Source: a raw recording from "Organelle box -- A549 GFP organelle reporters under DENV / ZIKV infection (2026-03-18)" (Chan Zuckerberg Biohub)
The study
Live A549 human lung adenocarcinoma cells, each well carrying one GFP-tagged organelle marker, were imaged in 3D every 6 h on a spinning-disk confocal in two uninfected wells, one Dengue-virus well and one Zika-virus well.

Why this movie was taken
It is one of 16 uninfected fields (wells A2, B2) for the TOMM70 marker, to compare with 8 Dengue and 9 Zika fields. It was not chosen for what it shows and may be uneventful. Two grey panels show the same field. Left: GFP-TOMM70 (mitochondrial outer membrane), a maximum projection that may not span the cells' whole depth, reduced in size, gamma 0.7, fixed contrast; the brightest parts can saturate. Right: label-free phase reconstructed from brightfield, one plane. 0.353 µm per pixel. Only 4 frames, at 0, 6, 12 and 18 h after the first; cells can move, divide or detach unseen between them. No virus was added to this well. There is no nuclear or infection channel, and no added correction for bleaching, drift or focus. Fields of one well may overlap and are not independent replicates.

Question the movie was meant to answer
Without virus, do the mitochondrial network, its brightness and the cells' shape, number and arrangement change over 18 h, and if so how?

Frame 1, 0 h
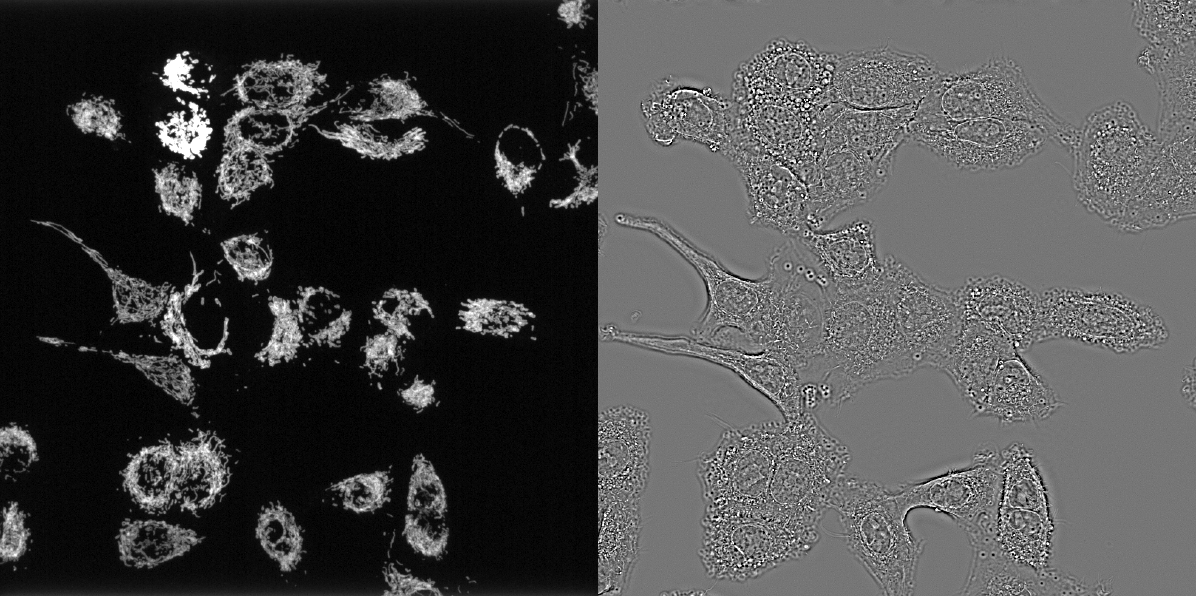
These are A549 lung adenocarcinoma cells, whose mitochondria are outlined by GFP-TOMM70, an outer-membrane receptor that receives chaperone-bound precursor proteins, notably metabolite carriers, for import. In other work TOMM70 also links mitochondria to MAVS antiviral signalling, one reason to follow it in virus-infected cells. Fusion, fission and transport along microtubules normally keep the network remodelling within minutes, so 6 h sampling will show its outcome rather than its individual steps. With no virus added, the series asks how far growth, migration and division alone change mitochondria and cell arrangement.

The cells are subconfluent and attached, mostly spread in contacting islands with open substrate between them. Most carry tubular mitochondria concentrated around dark nuclear regions and sparse in the thin periphery, though in some the network is gathered to one side of the nucleus. Two elongated cells extend long processes into free space, with mitochondrial filaments aligned along them, probably on microtubules. Two neighbouring, granule-rich cells have far brighter mitochondria that look short and thick; they probably express more tagged receptor, perhaps as sisters, but saturation exaggerates the thickness and stress cannot be excluded. No cell is clearly rounded for mitosis, so the population appears to be mainly in interphase.

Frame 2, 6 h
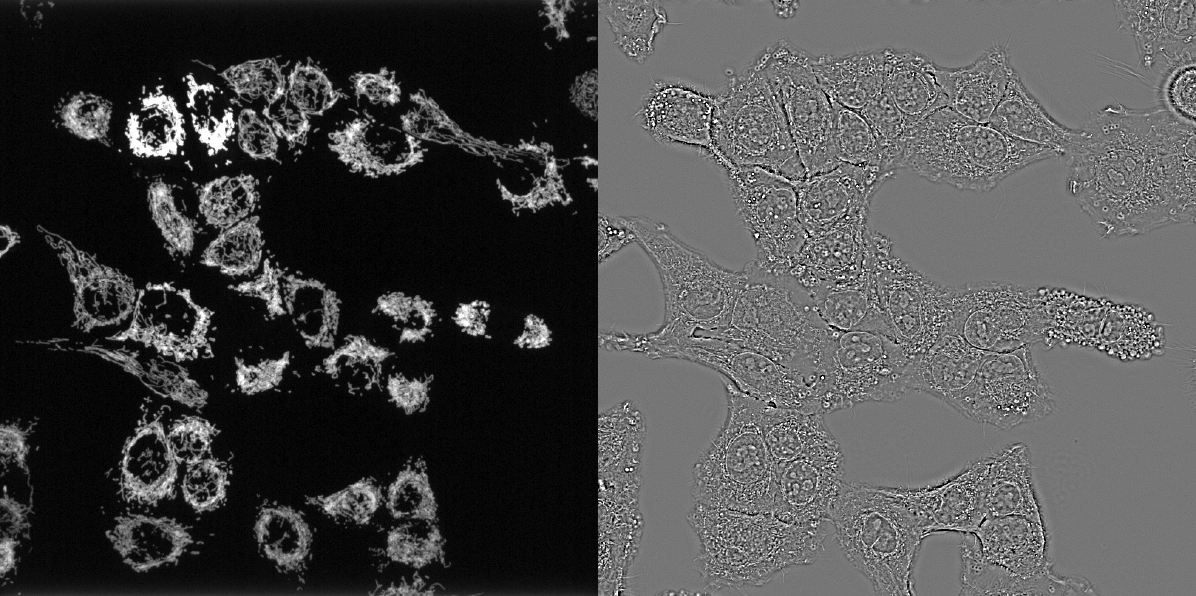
Proliferation and migration are remodelling the monolayer, and the mitochondria are being shared out and rearranged with it. Nuclei in view rise from about 34 to about 42, counted by eye. In the lower-left island, one of two large neighbours seems replaced by two small cells, and in the upper island the cells beside the bright pair have gained about two smaller neighbours. These are probably divisions completed between frames, though immigration cannot be excluded. The granular cell at the end of the middle island now has two nuclei with a boundary between them and a mitochondrial cluster at each far end, so it has probably just divided. The clusters hold about 55% and 45% of the TOMM70 signal, together matching the single network before. The lower-right island has not divided: its two stacked cells already had separate nuclei and networks at 0 h. A rounded cell with a compact mitochondrial ball at the right edge, still anchored by retraction fibres, is probably mitotic, or else detaching.

The two brightest cells stay adjacent but have shifted side by side and flattened, with fewer granules and clear perinuclear mitochondrial rings. That favours high marker expression over progressive stress. The upper of the two long-process cells has broadened. At the far end of the upper island, where two cells now number three, a spindle-shaped one carries a broad bundle of mitochondrial filaments along a process that held only a few strands before. Most networks remain tubular, and their signal is at most about a tenth lower.

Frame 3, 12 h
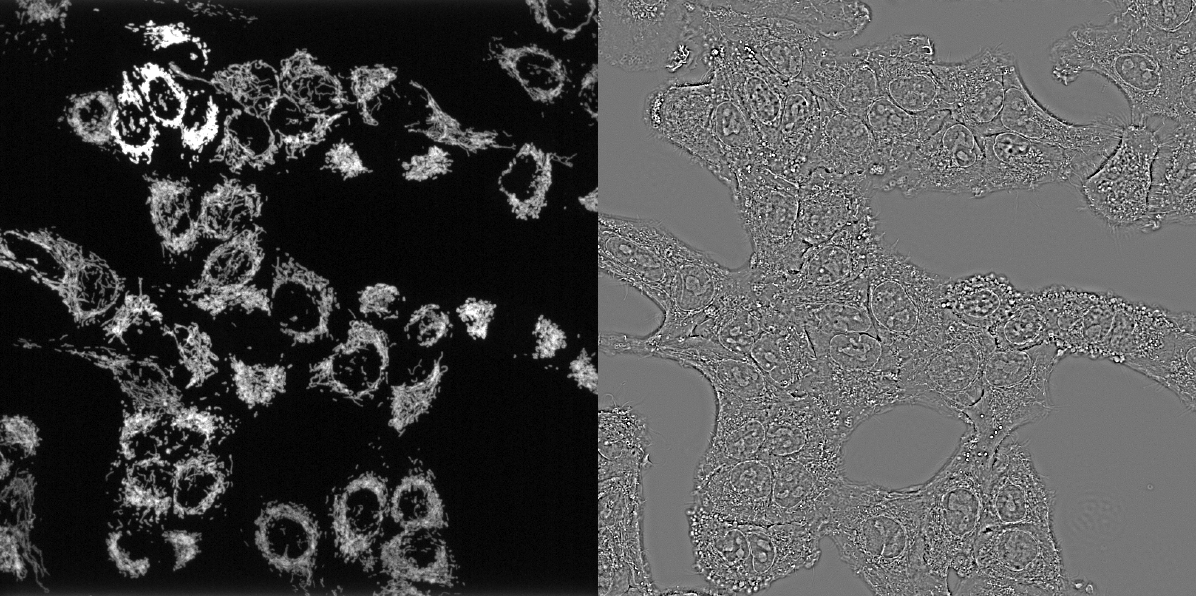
Proliferation is now the main change, and mitochondria are being inherited along with it; nuclei in view rise from about 42 to about 52. The two brightest cells have become a group of four, each with its own nucleus and all still far above their neighbours, as expected if both divided and passed on their high TOMM70 expression; this further weakens progressive stress as the explanation. Elsewhere, single networks have been replaced by adjacent pairs: the large crescent cell in the upper island, the large ringed cell at left, the bottom cell of the lower-left island and a cell beside the granular pair. The rest of the lower-left island has gone from three cells to four. Most are probably daughters. The bottom pair of nuclei touch with no clear border between their cytoplasms, so one binucleate cell is possible, its mitochondria in near-equal halves on opposite sides. Many have compact, one-sided networks, perhaps because they have not fully respread.

At the right, a broadly spread cell has pulled in sharply, leaving retraction fibres around it, and no nuclear outline shows inside its incomplete mitochondrial ring. It is probably rounding up for mitosis, though simple retraction is possible. The rounded cell at the right edge is gone from view; spread cells now occupy its place, but its fate is unresolved. The granular pair keep their mitochondria on the far sides of their adjacent nuclei.

A cell from the middle island has stretched to meet the lower-right island, its mitochondria elongated that way, enclosing a patch of bare substrate. Most networks remain tubular, without general dimming since 6 h.

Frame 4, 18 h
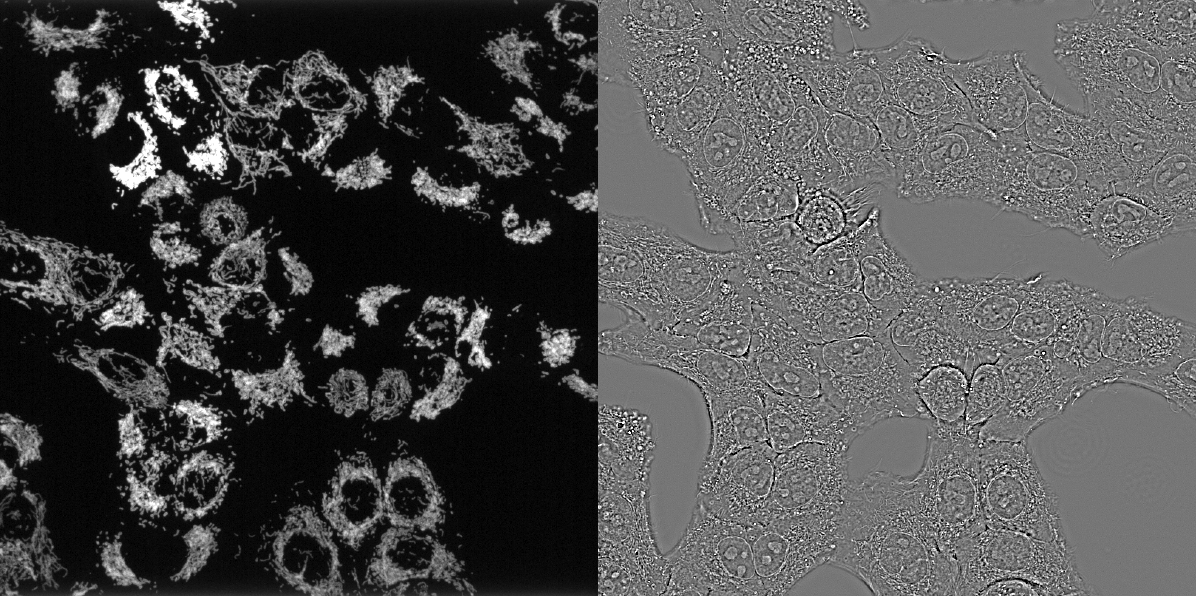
Division is now caught more directly, and it goes with more cells filling the substrate: nuclei in view reach about 58, and bare substrate has fallen from roughly a third to a quarter of the field since 12 h. Below the bright group, one cell has rounded up with retraction fibres still anchoring it, while its mitochondria form a ring around a clear centre; it is probably in mitosis, the spindle and chromosomes excluding mitochondria. Where a large ringed cell sat in the middle island, two small round cells now lie side by side with matching mitochondrial rings, probably new daughters that have not yet respread. Each holds about half of the pair's TOMM70 signal, within roughly 5 percentage points, and their mitochondria are already thin tubules curving around the cell. Other pairs of compact, one-sided networks suggest further divisions.

The four brightest cells persist but have spread apart, keeping their high TOMM70 signal. The granular middle-island cells have flattened and their granularity is back to that of the other cells, arguing against progressive damage. Cells have halved the enclosed bare patch and narrowed the upper-right gap, by spreading, migration or both.

Across 18 h, mitochondrial shape varies with cell shape and division: tubules persist in many spread cells, without general collapse. Typical network brightness fell only about 12%, mostly before 6 h, with falls of 8 to 9% in two other uninfected fields, so it is not a sign of declining mitochondria here.

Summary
A549 cells multiplied and spread while keeping a mostly tubular mitochondrial network, which GFP-TOMM70 outlines at its outer membrane. At 0 h, contacting islands were separated by open substrate, and two cells sent long processes lined with mitochondrial filaments into it. By 6 h, cells in the upper and lower-left islands and the granular cell of the middle island had given way to smaller neighbours, probably daughters, and a rounded cell stood at the right edge. By 12 h, the two brightest cells had become four, more paired networks had appeared, one cell had contracted onto retraction fibres, and islands had joined around a bare patch. At 18 h, one rounded, probably mitotic cell held its mitochondria in a ring, two small round neighbours carried matching networks, and cells had narrowed the gaps.

Mitochondria must grow and be partitioned at division, then respread along the cytoskeleton. The movie shows the outcomes: shares between 50:50 and 55:45 in three probable pairs, compact networks in many small cells, and extended tubules in well-spread ones. Fusion, fission and import themselves were not resolved.

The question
Largely answered for this field. Nuclei in view rose from about 34 to 42, 52 and 58 (0, 6, 12, 18 h), counted by eye and including edge cells. That is a doubling time near 23 h, close to the 20 to 21 h cell cycle measured for A549 [PMC4964947], so division can explain most of the gain, with some immigration. It was uneven: the four cells clearly in view in the lower-right island at 0 h were still four at 18 h. Cell cover rose from about 51% to 77% of the field, as in other uninfected fields, so the mean footprint per nucleus shrank only about 10%; crowding came mainly from filling bare substrate. The long processes shortened or merged into islands. Mitochondrial area rose about 60% and total TOMM70 signal about 45%, the latter a lower limit because the brightest cells saturate, so mitochondria roughly kept pace with cell number. Tubules persisted, while one-sided, compact networks became more common by eye, especially at 12 and 18 h. Typical network brightness fell about 12%, mostly by 6 h, and 8 to 9% in two other uninfected fields; bleaching, cell shape and expression cannot be separated. The projection may miss depth, six-hour gaps hide most divisions, and one field cannot represent the wells.

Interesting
1. The bright cells went from two to four (6 to 12 h) and at 18 h were still at least twice as bright as the typical network. TOMM70 expression may be a heritable clonal state, from higher transgene or locus activity. Another field of the same well also holds a few persistently bright cells. Moderately sure; they became less saturated as they flattened and divided, and saturation prevents measuring dilution. Track lineages with unsaturated imaging and compare GFP with total TOMM70.

2. In four probable sister pairs at 12 h, mitochondria gathered on the sides of the nuclei facing away from each other. At 18 h this held in the granular pair and the bottom pair of the lower-left island, but was lost in two others. Sisters may start with mirror-image polarity that fades as they move, perhaps through centrosome position or their shared contact. Low to moderate confidence: pairs were partly chosen for their separated networks, and the bottom pair may be one binucleate cell. Image every 5 to 10 minutes with membrane, centrosome and microtubule markers, then perturb microtubules or cell contacts.

3. The granular middle-island cell became two cells by 6 h. Granularity rose then, stayed high at 12 h and matched the other cells by 18 h as the pair flattened. The granules could be lipid droplets or endolysosomes crowded together while daughters are compact, or a reversible metabolic state. Low confidence, since focus affects phase contrast. Test with lipid and lysosome dyes in tracked cells.

